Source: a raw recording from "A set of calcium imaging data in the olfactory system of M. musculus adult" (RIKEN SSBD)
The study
In vivo two-photon GCaMP imaging of the adult mouse olfactory system, comparing activity during nasal airflow (natural breathing, artificial sniffing or continuous flow) and during odors at several dilutions.

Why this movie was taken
It is one recording of many, from the olfactory bulb with valeraldehyde 1:1000 and, instead of sniff pulses, continuous nasal airflow; a companion recording uses one artificial sniff per 0.6 s. Odor, dilution and airflow are inferred from file labels; the odor itself may be pulsed. The signal is thought to come from mitral/tufted cell dendrites in glomeruli (inferred). GCaMP variant and genotype are not given. Both panels show the same 509 x 24 µm strip (0.66 µm per pixel). Top: gray fluorescence, lightly smoothed. Bottom: dF/F against the mean of 41-46 s, blurred 4 µm: black no change, red +30%, yellow +80%, white +150% or more, blue -25%, cyan -50%. 188 frames, 0.106 s apart, each the mean of 3 scans, cover 41.0-60.8 s of a 315 s recording. Stimulus times were not recorded; the first of six presentations is inferred at about 48 s. No motion or bleaching correction; detector offset not subtracted.

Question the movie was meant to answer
Does fluorescence in this strip change around the inferred odor time under continuous airflow, and if so where, when and in which direction?

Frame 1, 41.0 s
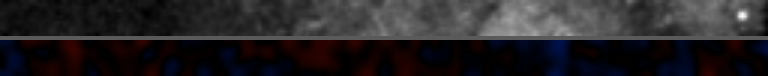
In this mouse, olfactory sensory axons from the nose converge on glomeruli, each collecting input from neurons that share one odorant receptor. There they release glutamate onto the dendritic tufts of mitral and tufted cells, while periglomerular and other local interneurons shape that drive through inhibition. GCaMP reports calcium entering these cells, thought here to be the mitral/tufted dendrites, so a rise would mean excitation and a fall below baseline could mean suppressed ongoing activity.

Breathing normally delivers odor in pulses, and sensory neurons also respond to airflow pressure, which helps lock bulb activity to the sniff. Continuous flow removes that rhythm, so the experiment asks whether valeraldehyde alone can drive or suppress these glomeruli, and whether the response lasts or adapts.

At present the tissue is at rest, about 7 s before the inferred odor. Resting fluorescence is uneven: a broad bright patch, probably glomerular neuropil, lies between dimmer regions, and a compact spot about 7 µm across near the brighter end may be a small cell body or a bright process. Brightness here reflects expression and depth as well as calcium. The dF/F shows only weak, scattered rises and dips that match no structure, so they are probably mostly photon noise, and no glomerulus is clearly active.

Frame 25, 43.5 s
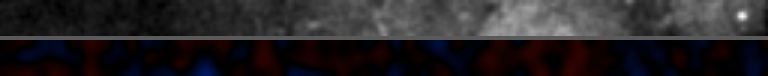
Before any odor is expected, the broad bright patch already fluctuates as a unit, in several small swings rather than one. It dips about 5% below baseline at 41.4 s, rises about 9% at 41.6 s, 8% at 42.2 s and 7% at 42.7 s, returns to baseline by 43.1 s and dips again, by about 6%, at 43.3 s. Both halves of the patch move together, while the compact spot and the dim regions stay within about 4% of baseline. That fits one glomerulus whose dendrites share input, and it amends the earlier note: here some of the fluctuation does follow a structure, so it is not all photon noise.

In other work, external tufted cells burst intrinsically and are entrained by sensory input [PMC13116878]; coupling through gap junctions and shared glutamate could then lift calcium briefly across the tuft. Airflow-driven input is another possibility, because even unpatterned airflow excites about half of glomeruli [PMC13116878]. Slight movement in depth is less likely, since the compact spot holds steady. These swings set the spontaneous variation, roughly 10% either way, that any odor response here must exceed or outlast.

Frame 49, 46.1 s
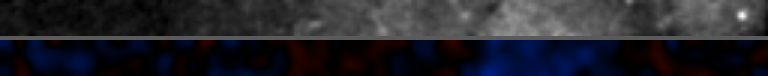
The glomerulus in the broad bright patch keeps flickering as a unit, and its swings now lean below baseline. Its calcium signal dips about 8% at 43.9 s, is 2-4% above baseline for much of 44.0-44.4 s, dips 9% at 44.6 s, and then falls repeatedly, by about 5-7%, at 45.3, 45.7 and 46.0-46.1 s, returning to baseline or just above it in between. So this is a run of short pauses, each lasting one or two samples, rather than one sustained quiet phase. Neighbouring neuropil and the compact spot show no matching drops, which argues against a change in laser power or detection.

The baseline averages over the small rises, so values below it probably mean lulls between bursts, as calcium is cleared from the dendrites and GCaMP unbinds. Active inhibition by periglomerular cells could deepen them, but the movie cannot show that. These dips come about 2-4 s before the inferred odor onset, so they are probably spontaneous, and a later dip of this size and brevity alone would not demonstrate odor-evoked suppression.

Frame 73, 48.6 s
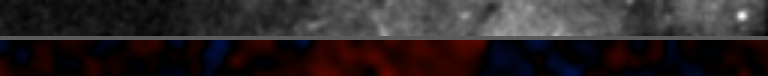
A second territory, the moderately bright neuropil beside the broad glomerulus, now rises weakly but coherently. At 48.5-48.6 s its calcium signal is about 6% above baseline across roughly 110 µm, slightly more than its isolated 4% rises at 46.7 and 47.6 s, and the rise stops abruptly at the edge of the broad glomerulus, which is slightly below baseline. That border fits separate glomeruli with different receptor inputs, one or two of them in the active stretch. A shared change in light or detection would not respect it. The timing, just after the inferred onset, suits the start of valeraldehyde-driven glutamate release onto the mitral/tufted dendrites, but an event this small could be spontaneous unless it persists or recurs.

The broad glomerulus meanwhile continues its own swings: it touches baseline at 46.4 s, dips to about 10% below at 46.7 s, rises 6% at 46.9 s, dips 7% at 47.6 s, rises 10% at 47.8 s, and is again about 6% low at 48.2 and 48.5 s. Because similar swings preceded the inferred odor, these last dips are not evidence of evoked inhibition.

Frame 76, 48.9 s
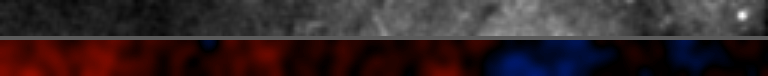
A third territory, the dim tissue at the end far from the compact spot, now shows a calcium rise of about 11%. It was at baseline through 48.8 s, then rose together across roughly 80 µm by 48.9 s, with weaker rises of about 4-8% beyond. Its own fluctuation before this was only about 1.5%, so photon noise alone is a poor explanation. The onset fits glutamate from sensory axons depolarising mitral/tufted dendrites that are weakly labelled or out of focus. A later start here than the first weak rise in the bright neuropil could reflect receptors with lower affinity for valeraldehyde, but that first rise was small and one sample cannot establish a response.

The moderately bright neuropil falls from about 6% to 2% at 48.7 s, then holds near 4% at 48.8-48.9 s. This weak, lingering elevation neither confirms nor excludes odor drive.

The broad glomerulus is about 3% above baseline at 48.7 s, then falls to about 6% below by 48.9 s. Lateral inhibition through interneurons could produce this opposite change, but the dip is smaller than its pre-odor lulls, so a spontaneous one remains likely.

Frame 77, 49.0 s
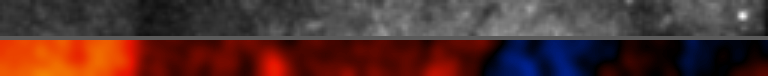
The glomerulus in the dim end tissue is now strongly excited: its calcium signal jumps from about 11% to roughly 45% above baseline within 0.1 s, and the raw fluorescence visibly brightens too. The rise fills about 90 µm, a plausible glomerular width, and stops sharply at the neighbouring tissue. It far exceeds every pre-odor swing, so this is the first convincing candidate for a valeraldehyde response. Many sensory axons sharing one receptor probably release glutamate together, and dendritic coupling and shared glutamate could recruit the whole mitral/tufted tuft. It occurs without imposed sniff pulses, although the odor time is still inferred.

The adjoining tissue follows more weakly, at about 10-13% across most of its length up to the broad glomerulus, with a stronger focus about 15 µm wide. In the bright neuropil this builds on the 4% elevation before it and strengthens the case for odor drive there. The broad glomerulus is about 8% below baseline, which is compatible with lateral inhibition but still within its spontaneous lulls.

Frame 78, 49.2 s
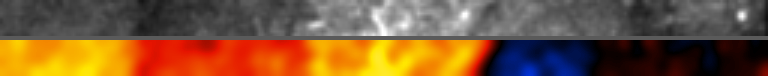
The moderately bright neuropil beside the broad glomerulus now fires strongly: its calcium signal jumps from about 11% to roughly 67% above baseline, filling about 120 µm and stopping sharply at the broad glomerulus. Branch-like processes and small spots brighten within it, probably thick dendrites or juxtaglomerular cell bodies. The compact spot elsewhere stays steady, which argues against a general shift in focus.

The tissue between this territory and the end glomerulus joins more weakly, at about 35-40%, with clear steps at both borders, so it is probably a separate glomerulus. Its smaller value need not mean weaker drive, because unsubtracted detector offset reduces dF/F most in dim tissue. The end glomerulus, which led by about 0.1 s, climbs on to about 70%.

Near-simultaneous recruitment suggests shared sensory input, probably valeraldehyde reaching several receptor types. The broad glomerulus stays about 9% low, with patches near 15% toward its active neighbour. That is no deeper than its spontaneous lulls, but it has now lasted three samples, whereas none of the pre-odor dips stayed 5% or more below baseline for more than two. This makes lateral inhibition more plausible but unproven.

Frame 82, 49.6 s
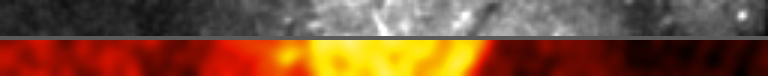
The excitation turns out to be a brief, shared burst that the territories leave at different speeds. The moderately bright neuropil peaks at about 110-120% above baseline at 49.3-49.4 s, with its branch-like processes near 150%, then eases to roughly 80% by 49.6 s. The end glomerulus, which led, falls faster, from about 70% at 49.3 s to 20% at 49.6 s. Sensory drive there has probably dropped, through presynaptic inhibition, receptor adaptation or loss of synchrony, while pumps clear calcium; longer firing or slower clearance could explain the lag next door.

The tissue between them peaks near 55%, then fades first on the end-glomerulus side. Towards the bright neuropil it stays near 30%, with a small, still active focus, possibly a juxtaglomerular cell. It may therefore contain two units, rather than the one I proposed.

The broad glomerulus leaves its dip after 49.4 s and reaches about 10-15% above baseline while its neighbour is still strongly active. Inhibition simply tracking that neighbour now looks less likely, though late weak excitation could override it.

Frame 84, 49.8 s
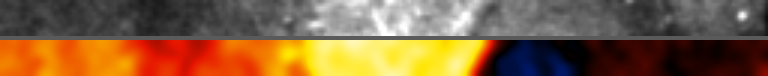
The excited glomeruli now fire a second burst, about 0.8 s after the first began, so my earlier reading of one brief burst needs correcting. The end glomerulus holds near 20-25% above baseline at 49.7 s, then jumps to about 50% by 49.8 s. The intermediate tissue rises less, and the moderately bright neuropil climbs from about 80% back above 100% before it had recovered. This quick re-excitation argues that lasting receptor adaptation did not end the first burst. External tufted cells burst intrinsically and follow patterned sensory input [PMC13116878], so they could pace it even without sniff pulses; residual breathing or pulsed odor delivery could too.

The broad glomerulus again moves oppositely, falling from about 12% above baseline at 49.6 s to about 4% below, with patches near 10% below in the half nearest its active neighbour. The repeated opposition is consistent with lateral inhibition, but the level reached is well within its spontaneous swings, and its fall starts by 49.7 s, before the visible second rise. A shared rhythm in opposite phase or a spontaneous lull therefore remains possible.

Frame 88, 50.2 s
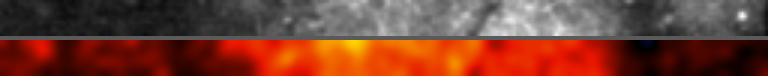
The broad glomerulus switches from below baseline to its strongest excitation so far, just as its neighbours finish their second burst. Its calcium signal crosses baseline between 49.9 and 50.0 s, jumping to about 18%, then climbs across the whole tuft to about 32% by 50.2 s, some three times its largest pre-odor swings of roughly 10%. The compact spot and the tissue beyond change by no more than about 7%, which argues against a general optical shift.

The bright neighbour peaks near 125% at 49.9 s and falls to just under 50% by 50.2 s, faster than after its first burst. The end glomerulus falls from about 60% to 15%.

The rise starts while the neighbour is still above 100%, so simple release from inhibition that tracks it fits poorly. Delayed excitation is likelier: weaker or later sensory input, perhaps held back by early periglomerular inhibition. In other work, mitral/tufted responses to one inhalation vary in latency more than their sensory input does [PMC6597857]. Because the earlier small rise also followed the neighbours' peak, these glomeruli may prefer different phases of a shared rhythm, whether circuit-generated, respiratory or imposed by odor pulsing.

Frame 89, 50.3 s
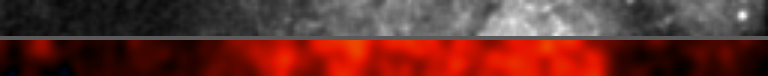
The bursting neighbours are shutting off while the broad glomerulus stays excited. The moderately bright neuropil falls from just under 50% to about 27% above baseline in 0.1 s, and the intermediate tissue drops to roughly 5-15%, with a focus beside the bright neuropil still near 27%. The end glomerulus is close to baseline, at about 5%, apart from a small brighter patch. Falling from about 125% in roughly 0.4 s, the bright neuropil has probably almost stopped firing, leaving pumps to clear calcium and GCaMP to unbind. Its slower fall after the first burst therefore probably reflected continued firing more than slow clearance.

The broad glomerulus holds near 30% across its whole tuft. If its indicator and clearance are similar, holding level while the neighbour loses nearly half implies continuing calcium entry, so its mitral/tufted dendrites are probably still being driven. This also argues against light scattered from the neighbour, which would fade with it. The two territories now nearly match in dF/F, but one is falling and the other is near its peak, which supports the different-phase interpretation.

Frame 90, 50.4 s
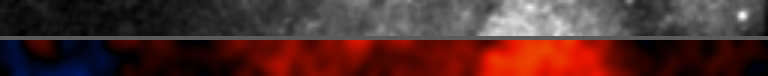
The bright neuropil has nearly finished its second burst while the broad glomerulus keeps firing, so the sharp border between them has returned. The neuropil's calcium signal halves from about 27% to 14% above baseline, continuing the decay expected once calcium entry stops. It empties almost evenly: the half touching the broad glomerulus and the half farther away are both near 14%, so its dendrites behave here as one unit, and the still active neighbour is not visibly speeding the loss on its side.

The broad glomerulus is at about 34% across its tuft, the highest it has reached, strengthening the case for continued drive and against light scattered from its neighbour.

The end glomerulus, which led the bursts, has emptied completely and sits about 2% below baseline, patchily. A single dip this small is close to its resting variation, so it shows that the excitation there has ended but not yet that anything suppresses it.

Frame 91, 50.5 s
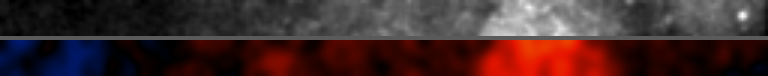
The end glomerulus, first to fire, is slipping below its resting level after its second burst: its calcium signal averages about 4% below baseline, reaching about 8% in places, and the low area now covers roughly 70 µm. The dip has grown since the last sample and its earlier fluctuation was only about 1.5%, so photon noise is becoming a poor explanation, though slight movement could still contribute. Dendrites falling below rest have probably lost some ongoing activity, through periglomerular inhibition recruited by the burst, an intrinsic post-burst pause or reduced sensory input. The movie cannot separate these.

The bright neuropil drains evenly to about 6-7% above baseline. A focus about 25 µm wide near its border with the intermediate tissue remains near 12%, close to where activity lingered after the first burst, so a late-firing unit or slowly clearing cell may lie there.

The broad glomerulus holds at about 30% across its tuft with its neighbour nearly silent, so its calcium entry probably continues independently of that neighbour.

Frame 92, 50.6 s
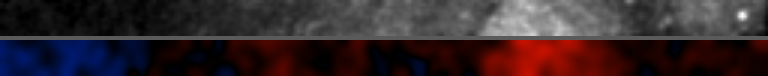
The broad glomerulus has begun to come down from its delayed burst, the last of the active territories to do so. Its calcium signal falls from about 30% to 19% above baseline across the tuft, and to about 11% at the edge facing the bright neuropil. A loss of roughly a third in 0.1 s resembles the neighbour's decay once its firing stopped, so calcium entry has probably dropped sharply, at least for the moment. The decline starts about 0.5 s after the neighbour's, which keeps the different-phase interpretation.

The end glomerulus deepens to about 7% below baseline, its third low sample, and the dip now fills about 95 µm, close to the width of its burst. That match, at several times its resting variation, makes photon noise unlikely and favours glomerulus-wide post-burst suppression, though its mechanism stays open. In such dim tissue the unsubtracted offset probably makes the true fall larger.

The bright neuropil is within about 2% of baseline, and the focus near its far border fades to about 7%, so its lingering signal was probably slow clearance or the tail of late firing.

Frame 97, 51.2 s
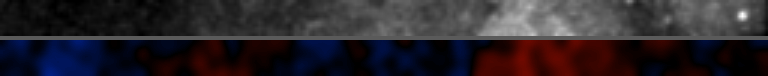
The broad glomerulus fires again, this time alone. Calcium holds near 20% above baseline through 50.7 s, returns to about 27% across the tuft at 50.8-51.0 s, then falls to about 9% by 51.2 s. Its mitral/tufted dendrites therefore received or generated a second bout of excitation about 0.4-0.5 s after the first peaked, so the decline at 50.6 s was a pause and not the end of the response.

The bright neuropil stays near baseline throughout, although its own two peaks were about 0.5 s apart. A similar tempo without a matching burst next door argues against simple alternation and suggests that each glomerulus gates a common rhythm or paces itself.

The end glomerulus is at its lowest here, 8-9% below baseline from 50.7 to 51.1 s, and is recovering patchily, to about 5% below, by 51.2 s. Suppression that builds over several samples and lasts some 0.7 s favours sustained inhibition or reduced sensory input over a noise dip. The bright neuropil ends about 2% below baseline, too faint to call suppression.

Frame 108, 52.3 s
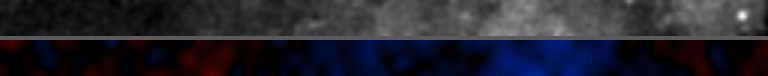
The glomeruli are winding down from the bursts, and the broad glomerulus ends below its resting level. Its calcium signal drains from about 9% above baseline to near zero by 51.3 s, then returns to about 8% at 51.8 s. That rise is no larger than its pre-odor swings, so it may be a fading third bout or ordinary spontaneous activity. Between 52.1 and 52.3 s the whole tuft drops from just above baseline to about 9% below while the compact spot holds steady. Ongoing dendritic activity has probably paused, but this resembles the pre-odor lulls and does not yet show evoked suppression.

The end glomerulus stays about 3-4% low until 51.8 s, is nearly recovered by 52.1 s and reaches baseline by 52.3 s. Its below-rest period therefore lasted about 1.5 s or more, weakening gradually, as waning inhibition or returning sensory input would produce.

The bright neuropil hovers near baseline, 3-4% low at 51.7 and 52.3 s. The intermediate tissue keeps a faint average rise of 2-3%, briefly about 7% on its side toward the bright neuropil at 51.6 s, possibly residual drive.

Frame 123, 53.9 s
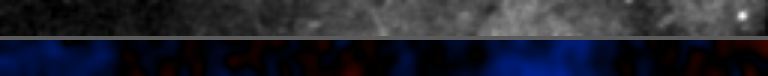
The broad glomerulus has mostly fallen quiet, broken by small, brief rises of its own, with no burst in its neighbours. From its low at 52.3 s its calcium signal returns to about 4% above baseline at 52.5 s, sinks to 4-8% below from 52.7 to 53.0 s, reaches about 8% above across the whole tuft at 53.4 s, and is about 9% below again by 53.9 s. The rise stops sharply at the bright neuropil and is no larger than the pre-odor swings, so it is probably spontaneous external tufted cell bursting, or weak airflow-driven input, rather than renewed odor drive. The lulls are no deeper than before the odor but last longer, up to about 0.4 s, so a modest loss of drive or added inhibition is possible alongside ordinary pauses between bursts.

The end glomerulus hovers 1-3% below baseline for most of this time and reaches about 5% below by 53.9 s. Prolonged inhibition or reduced sensory input could cause this, but slow drift in such dim tissue remains possible. The bright neuropil and intermediate tissue stay within about 3% of baseline, so no burst response is sustained there.

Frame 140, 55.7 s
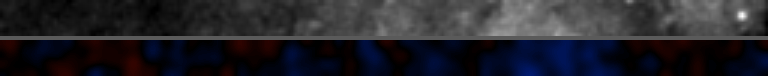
The broad glomerulus is in its deepest and most persistent lull of the movie, while the other territories rest near baseline. Its calcium signal reaches about 13% below baseline at 54.0 s, rises only to about 4% above at 54.8 s, drops to 10% below at 55.0 s, touches baseline at 55.3 s and sinks to about 11% below by 55.6 s, still 6% low at 55.7 s. Since about 52.2 s it has been low in most samples, averaging roughly 4% below baseline, lower than any stretch of similar length before the inferred odor. The compact spot and the tissue beyond show no matching fall, which argues against bleaching or a general optical change. The small rises still look like spontaneous external tufted cell bursts or weak airflow-driven input; reduced sensory drive, lingering inhibition or simply longer pauses between bursts could lower the average.

The end glomerulus is still about 3-5% low in places until 54.6 s, then becomes patchy and ends around baseline. That recovery makes slow drift less likely and fits fading inhibition or a spontaneous lull.

The bright neuropil and intermediate tissue show no event above about 3%. If odor is still present, adaptation or inhibition now holds these glomeruli down; if it has ended, the drive is simply gone.

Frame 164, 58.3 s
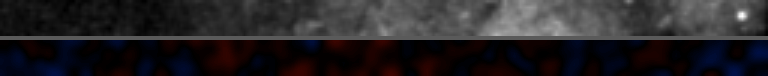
The broad glomerulus comes out of its lull early in this interval and resumes its brief swings. Its calcium signal dips once more, to about 10% below baseline at 56.0 s, then jumps to about 6% above at 56.2 s. Afterwards it fluctuates around baseline: about 6% low at 57.0 s, 5% up at 57.2 s, 6% low at 57.4 s, up 3-4% at 57.5-57.6 s, and about 7% up at 57.9-58.1 s, before settling at baseline by 58.3 s. The average is back near rest, which argues against bleaching or damage. Returning sensory input, fading inhibition or renewed external tufted cell bursting could each explain it.

The bright neuropil rises weakly, by about 5%, at 57.0 s and again at 57.6 s, across its width up to the broad glomerulus. The first coincides with a dip in the broad glomerulus and the second with a small rise, so these events give no consistent sign of lateral inhibition between them. The intermediate tissue is raised by only about 2-3% from 57.3 to 57.8 s. These events are far weaker than the earlier bursts, so they are probably spontaneous or weakly airflow-driven.

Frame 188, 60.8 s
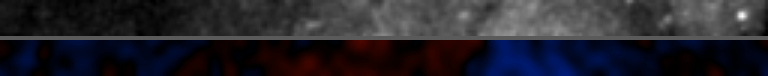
The broad glomerulus continues its small spontaneous swings, with no second odor-like burst anywhere. Its calcium signal rises about 7% across the tuft at 58.7 s, stays within about 3% of baseline from 58.8 to 59.7 s, rises 4% at 60.0 s, drops to about 8% below at 60.2 s and, after a brief rise of 3% at 60.7 s, is about 7% below at 60.8 s. These amplitudes match those before the odor, so the glomerulus is back to its resting behaviour and lasting damage or bleaching is unlikely. External tufted cell bursting, or weak airflow-driven input, probably accounts for the swings.

The bright neuropil is raised by about 3-6% at 58.8-59.0 s and again at 60.6-60.8 s. The latter rise leaves a sharp border with the low broad glomerulus at 60.8 s, but one sample earlier, when the neuropil was at its highest, the broad glomerulus was slightly raised too. Their fluctuations are therefore not consistently opposed at rest. The end glomerulus stays patchy and slightly below baseline, so none of the strongly excited territories has sustained its burst response.

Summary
Sensory axons expressing the same receptor excite mitral/tufted dendrites within a glomerulus, and local interneurons shape that drive. GCaMP reports the resulting calcium, here thought to be dendritic.

From 41 to 48 s only the broad glomerulus fluctuated clearly, in brief irregular swings of up to about 10% either way, probably spontaneous bursting or airflow-driven input. The bright neuropil rose about 6% at 48.5-48.6 s. The end glomerulus then fired first, reaching about 45% above baseline at 49.0 s and 70% by 49.2-49.3 s. The bright neuropil followed about 0.1 s later, peaking near 120% at 49.3-49.4 s, with weaker activity in the intermediate tissue. All three burst again at about 49.8-49.9 s.

The broad glomerulus dipped about 9% during the first burst, then fired at about 30-34% from 50.2 s and again at about 27% at 50.8-51.0 s. The end glomerulus sank 7-9% below baseline at 50.6-51.1 s, recovering by about 52.3 s. The broad glomerulus was low on average, by about 4%, from 52.2 to 56.1 s, then returned to its resting swings until 60.8 s.

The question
Yes for a change, not fully for its cause. Fluorescence clearly changes about 1 s after the inferred odor time. Increases dominate: the end glomerulus (49.0 s), bright neuropil and intermediate tissue (49.1-49.2 s), then the broad glomerulus (50.0-51.2 s). They far exceed pre-odor swings in the first three, and are about three times those swings in the broad one. The compact spot changes by only about 6% and does not shift, arguing against a general optical change. Decreases are smaller: the end glomerulus falls below baseline after its bursts, and the broad glomerulus's early dip (48.9-49.3 s) is no deeper than its spontaneous lulls, though it lasts longer. No burst is sustained. In the companion recording of the same strip under periodic airflow, the first rises come within about 0.03 s of the same recording times, so a scheduled stimulus rather than spontaneous activity almost certainly triggers them. Attribution to valeraldehyde rather than to its delivery is still unproven, because neither recording is an odor-free blank.

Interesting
1. The early glomeruli burst twice about 0.5-0.6 s apart despite continuous flow. Mislabelled airflow looks unlikely: the companion has a strong resting 0.6 s rhythm, with the end and broad glomeruli in opposite phase, while here no significant rhythm is present at rest. Yet the companion's odor bursts come at nearly the same times, so pulsed odor delivery, or circuit pacing by external tufted cells that burst intrinsically and follow sensory input [PMC13116878], may set them. Rhythm origin: low confidence. Record nasal pressure and odor concentration, and vary the flow.

2. The broad glomerulus peaked 0.5-1 s after the others and outlasted them, and the companion shows the same order. It may receive weaker or later input, or early inhibition; mitral/tufted latencies vary more than their sensory input explains [PMC6597857]. Strong lateral inhibition comes from only a few surrounding glomeruli in anesthetized mice [PMC6367436], so the neighbour's role cannot be assumed. The order is clear, its cause uncertain. Compare all six presentations and several dilutions, image axon terminals alongside dendrites, and silence periglomerular cells.

3. The end glomerulus led, then dropped 7-9% below baseline across its burst width, about five times its resting variation; detector offset probably makes the true fall larger. The companion shows a similar drop. Inhibition, an intrinsic pause or reduced input could explain it; I am fairly confident it is biological. Test with motion correction, then locally block GABA receptors or image axonal glutamate release.

